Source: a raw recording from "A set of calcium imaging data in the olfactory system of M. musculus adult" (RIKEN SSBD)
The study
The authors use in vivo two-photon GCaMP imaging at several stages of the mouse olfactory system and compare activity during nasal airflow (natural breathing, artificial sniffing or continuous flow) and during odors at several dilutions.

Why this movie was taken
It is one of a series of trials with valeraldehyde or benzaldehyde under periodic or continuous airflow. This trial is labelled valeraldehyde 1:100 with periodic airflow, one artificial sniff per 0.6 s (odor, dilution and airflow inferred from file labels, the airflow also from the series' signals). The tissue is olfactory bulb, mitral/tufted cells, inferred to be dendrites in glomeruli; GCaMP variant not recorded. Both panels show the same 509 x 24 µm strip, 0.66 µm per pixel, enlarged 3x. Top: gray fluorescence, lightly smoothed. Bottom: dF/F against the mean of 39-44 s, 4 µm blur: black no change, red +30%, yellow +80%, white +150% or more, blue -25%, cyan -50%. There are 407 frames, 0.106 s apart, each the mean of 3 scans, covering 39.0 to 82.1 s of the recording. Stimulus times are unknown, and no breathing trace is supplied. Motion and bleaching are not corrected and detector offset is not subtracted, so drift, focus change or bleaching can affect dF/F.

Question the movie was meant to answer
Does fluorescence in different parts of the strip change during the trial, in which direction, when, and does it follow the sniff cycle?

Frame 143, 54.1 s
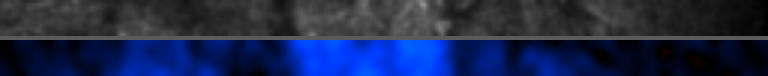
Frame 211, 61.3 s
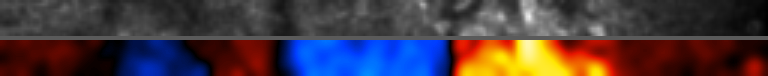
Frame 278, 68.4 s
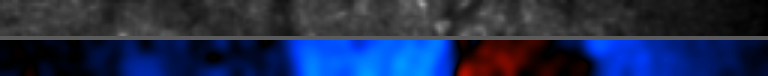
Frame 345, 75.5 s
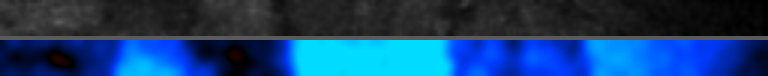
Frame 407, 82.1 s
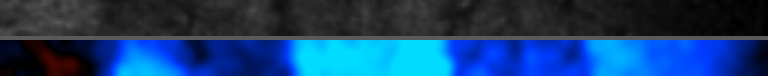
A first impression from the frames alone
The same odor leaves adjoining dendrites with opposite after-effects: about 12 s of depression next to persisting positive pulses. Seen: both regions rise strongly during the odor (farther-right dendrites 75-88% per sniff). Afterwards the farther-right dendrites fall to about 27% below their mean and are still 15-20% down at 73 s. The adjoining right-hand tufts stay near or above their mean and pulse up to about 40%. The kymograph line crosses this border. Over the 24 µm strip depth, one end turns negative while the other keeps small positive pulses. Airflow pulses continue throughout, so lost airflow cannot start the depression. Known: in other work, suppressed mitral/tufted calcium usually accompanies suppressed glutamate input [PMC8059884]. Inference: depletion or adaptation of one receptor's axons, local inhibition, or an intrinsic potassium current; the sharp border suggests that the effect is glomerulus-specific.

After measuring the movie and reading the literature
Neighboring glomeruli keep opposite traces of one odor
In two of two valeraldehyde trials, one patch of mouse olfactory bulb output dendrites that the odor had excited became dimmer than before when the odor ended, while the adjoining patch, also excited, ended up brighter than before.

What cannot be tested comes first: there is one field, no no-odor trial, no sensory-input or calcium-independent signal, and only one trial long enough to show the 12 s duration. The cause is therefore open.

In this strip of mouse olfactory bulb, blocks of dendrites, probably glomeruli, respond separately to airflow and odor. Valeraldehyde excited two adjoining blocks on the right. When the odor ended, the farther one, R1, fell abruptly to about 29% below its earlier mean and was still 21% down at 71-73 s. Its neighbor T dipped, rose to 23-28% above its mean and pulsed about twice as strongly with each sniff. The first reader's observation is real. Its late size is less certain: R1 was already declining, and a linear correction leaves about 10% at 71-73 s. T's late raw level is near baseline.

The opposite after-effects recur in 2 of 2 valeraldehyde trials, the second with continuous airflow, so sniff pulses are not needed. The dividing line is the same within one pixel after correcting the offset between fields, and benzaldehyde divides excited T from suppressed R along nearly the same line. After benzaldehyde, R was not depressed (0 of 1), while T rose further.

This makes block-specific after-effects likely. Adaptation of R fits its three trials: depressed only after excitation. Outside T, columns with larger odor responses end lower (r -0.64), as adaptation predicts. But T, the most excited, ends higher, and loss of airflow-maintained activity predicts the pattern as well (r +0.76); the predictors are correlated. When airflow stopped, R1 fell further, to -38%. The center block also dropped early, though drift can explain its late part. Inhibition and feedback remain possible.

Post-odor suppression of excited glomeruli, with activation of others, is already reported in mouse mitral/tufted dendrites (PMC13066794). What is left is a close-up of two adjoining, both excited blocks with opposite outcomes. The source paper could not be read and may plot these traces.

A change in sniff timing was also seen in one trial: R's pulses came 98-114 ms earlier and T's 66-96 ms later, while two left-hand blocks kept their timing. Additive light leak from T does not explain R's change. The benzaldehyde periodic trials do not support a general effect: 0 of 7 regions in one shifted by more than 41 ms, and the other was partly unreadable. It needs repeats of periodic valeraldehyde in this field.

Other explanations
1. Local or lateral inhibition, or feedback: about 30%. For: R suppressed during benzaldehyde while T is excited; early drop of C. Against: M/T calcium suppression usually accompanies reduced glutamate input (PMC8059884). Not testable here.
2. Bleaching, slow drift or axial focus: about 10% for the early effect, but perhaps half of R1's late value. Against: abrupt onset at offset, recovery, same border in a second trial, opposite neighbor. Axial motion and a no-odor trial cannot be checked.
3. Residual odor for T's elevation: about 20%. Against: T dips below baseline before rising in file 30, and its sniff lag moves away from its odor-time lag.
4. Light from T leaking into R: cannot make R negative; also unlikely for R's timing change, see novel case.

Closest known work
PMC13066794 (opened), nearest: two-photon imaging of M/T glomerular dendrites in mice, 5 s odors; ON-responding glomeruli are suppressed after offset, others activated; OFF patterns are anticorrelated with ON and persist. Same: cell type, glomerular unit, post-odor suppression and activation. Left as new: two adjoining blocks both excited by the odor with opposite after-effects, under controlled airflow and with sniff resolution, in 2 of 2 trials of one field.
PMC4585128 (opened): reduced odor responses for minutes after 30 s odor, attributed to the periphery; measures later responses, not resting level.
PMC8059884 (opened): M/T suppression usually with glutamate suppression; its window ends 0.5 s after offset.
PMC13116878 (opened): basal glomerular calcium partly driven by airflow.
PMC3578271 (opened): OFF and rebound responses in juxtaglomerular cells.

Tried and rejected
Processing: frames are means of 3 scans, dF/F is blurred by 4 µm and clipped at +150%/-50%. Blur can widen the border and clipping underestimates T during odor, but neither can make opposite signs; the unblurred-for-dF/F gray panel shows the same signs. The offset and the 39-44 s baseline can change sizes; detrending keeps the signs. Rejected: lateral motion, pre-odor noise, sniff pulses as necessary, additive leak of T as the reason for R's phase change. Not accepted: files 27 and 28 as same-field replicates. Not excluded: axial motion.

